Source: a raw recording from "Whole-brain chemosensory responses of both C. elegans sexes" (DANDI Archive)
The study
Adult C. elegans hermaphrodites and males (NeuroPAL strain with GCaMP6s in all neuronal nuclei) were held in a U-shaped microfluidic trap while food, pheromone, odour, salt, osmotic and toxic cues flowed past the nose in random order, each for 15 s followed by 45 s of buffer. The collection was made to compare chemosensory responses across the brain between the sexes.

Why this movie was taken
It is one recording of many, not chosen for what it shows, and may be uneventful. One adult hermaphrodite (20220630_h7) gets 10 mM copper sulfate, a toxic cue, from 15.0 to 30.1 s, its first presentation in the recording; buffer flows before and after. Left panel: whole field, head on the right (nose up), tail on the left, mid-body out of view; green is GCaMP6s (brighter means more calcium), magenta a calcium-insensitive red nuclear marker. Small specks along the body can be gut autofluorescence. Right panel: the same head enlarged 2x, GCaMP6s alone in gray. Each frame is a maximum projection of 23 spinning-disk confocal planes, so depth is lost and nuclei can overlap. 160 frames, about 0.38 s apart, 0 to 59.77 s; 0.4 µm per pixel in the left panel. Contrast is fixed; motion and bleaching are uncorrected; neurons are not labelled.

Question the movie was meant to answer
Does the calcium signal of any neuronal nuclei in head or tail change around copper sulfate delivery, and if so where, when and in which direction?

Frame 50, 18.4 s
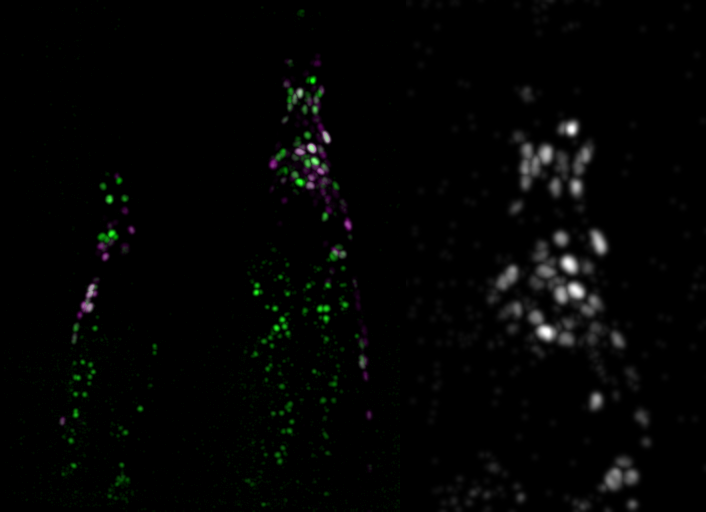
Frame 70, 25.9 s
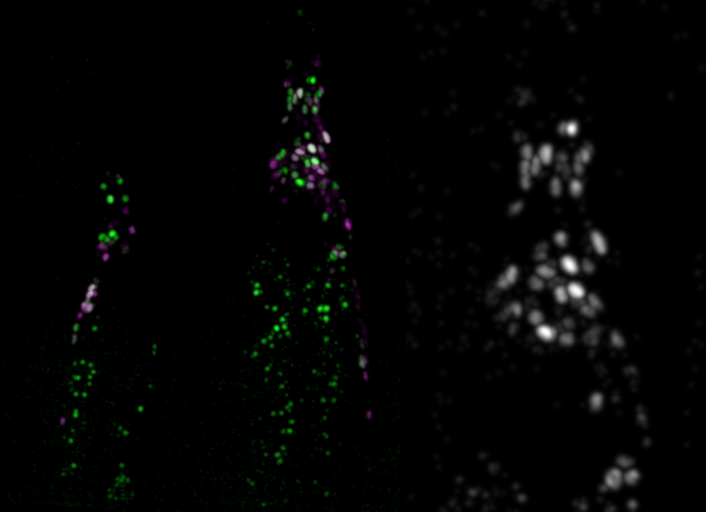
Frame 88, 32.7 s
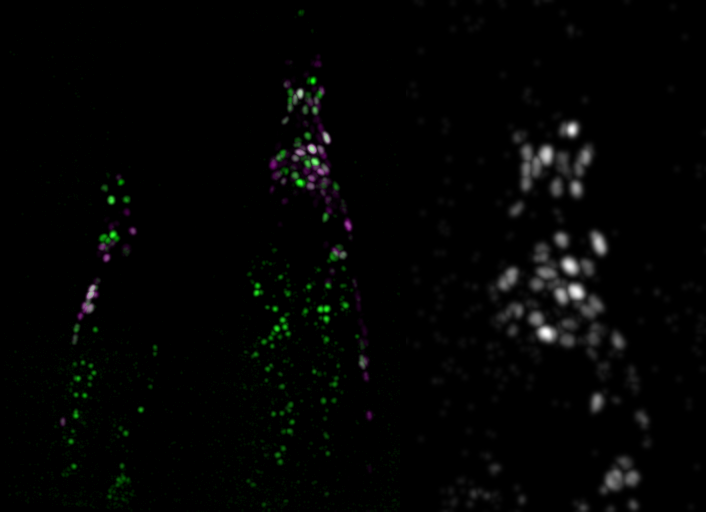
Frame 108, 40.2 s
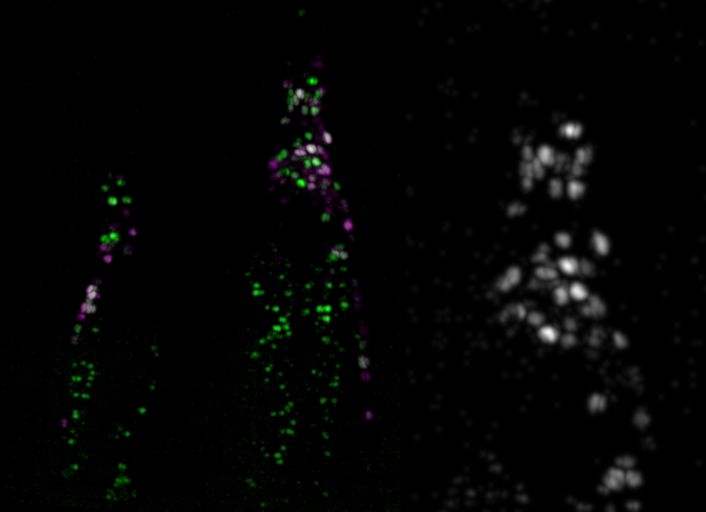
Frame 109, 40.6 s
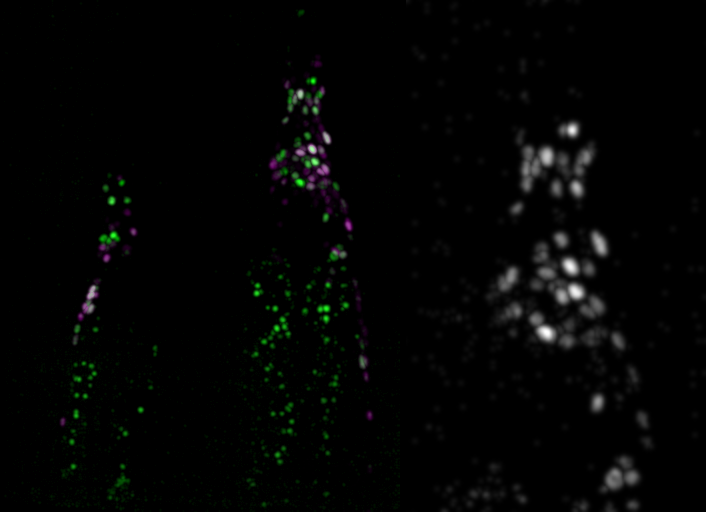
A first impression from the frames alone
A neuron is silenced during copper and overshoots after washout. Notes, from the marker that behaves as the calcium signal: the nucleus starts falling at about 16.2 s, stays at about half its level through the pulse, starts a steep recovery at about 31.6 s, and by about 36 s reaches nearly three times its level during copper. Both changes follow a valve switch by about 1.2 to 1.5 s, and the head is still at onset. Established: some chemosensory neurons are OFF-type. Inference: a calcium fall needs tonic influx that copper shuts off, so this is either an OFF-type amphid neuron or an interneuron inhibited by a copper-excited cell. Silencing by a toxic cue followed by a larger rebound would tell the animal that conditions have improved.

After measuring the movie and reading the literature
One head neuron quiets during copper, then rebounds
In one worm and one copper pulse, one unidentified head neuron out of about 45 measured dropped to about half its signal and rose above its starting level after washout; a similar pattern is published for other copper-sensing worm neurons, and the cause here is untested.

What could not be tested comes first. The movie holds one copper pulse in one worm, the nucleus is unnamed, and no second copper movie was available. The control came out partly against copper specificity: with plain buffer, one nucleus in another worm fell to 0.67 and rose 1.71-fold, with similar edge times. A flow-switch contribution therefore remains possible.

The observation itself holds. One nucleus at the rear ventral edge of the head cluster falls to 0.47 of its level during copper, then climbs to 3.4 times the copper level, 1.57 times where it began. The fall passes 3 SD at 16.16 s and the rise at 31.58 s, though a broken-line fit places onset near 15.0 s. Of 46 sampled points, two on this same nucleus are the only ones to change by a quarter in both directions.

Could the projection or motion have made it? In-plane motion could not: a shift of up to 1 pixel gives 9.3 to 13.5 at this spot, against 5.7 and 19.2 measured, and one time course explains 94% of the variance across the nucleus. The maximum projection could still hide a second active nucleus in depth.

The change is in magenta, the channel labelled calcium-insensitive. Green shows the rebound but barely the fall. A copper-excited nucleus rises 5.9-fold in magenta and 1.6-fold in green, which suggests exchanged channels; yet magenta is the more variable in only 18 of 38 nuclei. The raw file must decide.

I favour an OFF-type chemosensory neuron (0.55). It starts as early as the fastest copper-excited nucleus and recovers 2 to 3 s before three excited nuclei detectably decline. It takes no step near 48 s, when state-coupled nuclei change. Against this, no partner nucleus was found although amphid cells are paired, and it was already declining slowly before copper. Inhibition by an excited cell stays open (0.2), because nuclear calcium decays slowly. Loss of tonic influx and the meaning for the animal are untested.

Dip-and-rebound nuclei reached threshold in 4 of 5 other movies, one being the control; each was chosen after the fact, and placebo times sometimes match them. They are weak support.

The nearest paper opened, a review, reports an OFF response of ASI to copper sulfate; the tail neurons PHA and PHB fall in copper and rise on removal. The source paper could not be found. What is left is one more likely example of a known kind, in an unnamed cell. NeuroPAL identity plus repeated copper and buffer pulses in this worm would settle it.

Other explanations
1. Cell inhibited by a copper-excited neuron (0.2; can overlap with ASI). For: ON nuclei (166,315) 2.7 to 14.4 and (157,295) 3.0 to 11.3; correlations -0.70 and -0.68. Against: the target recovers 2-3 s before any ON decline, and two of three ON nuclei start only at 18.0-18.4 s, after it. Slow nuclear calcium decay weakens the recovery argument.
2. Flow, pressure or temperature change at the valve (0.15 as sole cause). For: in the buffer control 1 nucleus falls to 0.67 and rises 1.71-fold with the same edge times. Against: smaller, different worm, no rebound above baseline of comparable size (8.7 to 10.0, against 12.3 to 19.2).
3. Motion, focus, overlap or projection (0.05). Against: a check tests above. In-plane motion is excluded at the measured size; a second nucleus directly above or below with its own activity is not.
4. Motor-command state (0.05). For: correlation 0.45 with a falling nerve-cord nucleus, -0.56 with a state nucleus; a slow decline precedes copper. Against: 0.27 with the other state nucleus and no change near 48 s.

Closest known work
Nearest opened: PMC8045692 (review) says CuSO4 elicits an OFF response in ASI within an ASH-ASI reciprocal-inhibition circuit, citing Guo et al. 2015 (not opened), and that AWC is tonically active in buffer, silenced by odour and rises on removal. Same: cue and OFF rise. Differs: named cell; the passage does not state a fall during copper.
PMC5307315 (opened): PHA/PHB calcium falls in copper and rises on removal; the fall does not need unc-13, the rise needs unc-31. Same two phases; tail cells.
PMC13661047 (opened): ON and OFF clusters to bacterial pulses in whole-brain imaging.
PMC8604368 (opened): some neurons lock to buffer switches, supporting rival 2.
PMC6894930 (opened): ASK and AWC active at rest and inhibited by attractive odour.
PMC5931959 (opened): ASI/ASH antagonism in feeding.
Left as new: only a possible further cell with this response, not shown here.

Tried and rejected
Displayed green/gray panels: no nucleus shows the described fall; the flank of one near the site goes about 0.64, 0.5, 1.08. Peak finding first chose the steady neighbour (171,320), corrected in a check.
Channel exchange: evidence is mixed. For: ON nucleus rises 5.9-fold in magenta, 1.6-fold in green. Against or neutral: magenta is the more variable channel in only 18 of 38 nuclei, and median modulation depth is 0.42 in both.
A wide-window fall centroid lay 2.2 rows behind the rise centroid; restricted to the nucleus, both peak at (170,326) and centroids differ by 0.9 row. My first draft called the time course symmetric about the valve; that was not measured and is withdrawn.

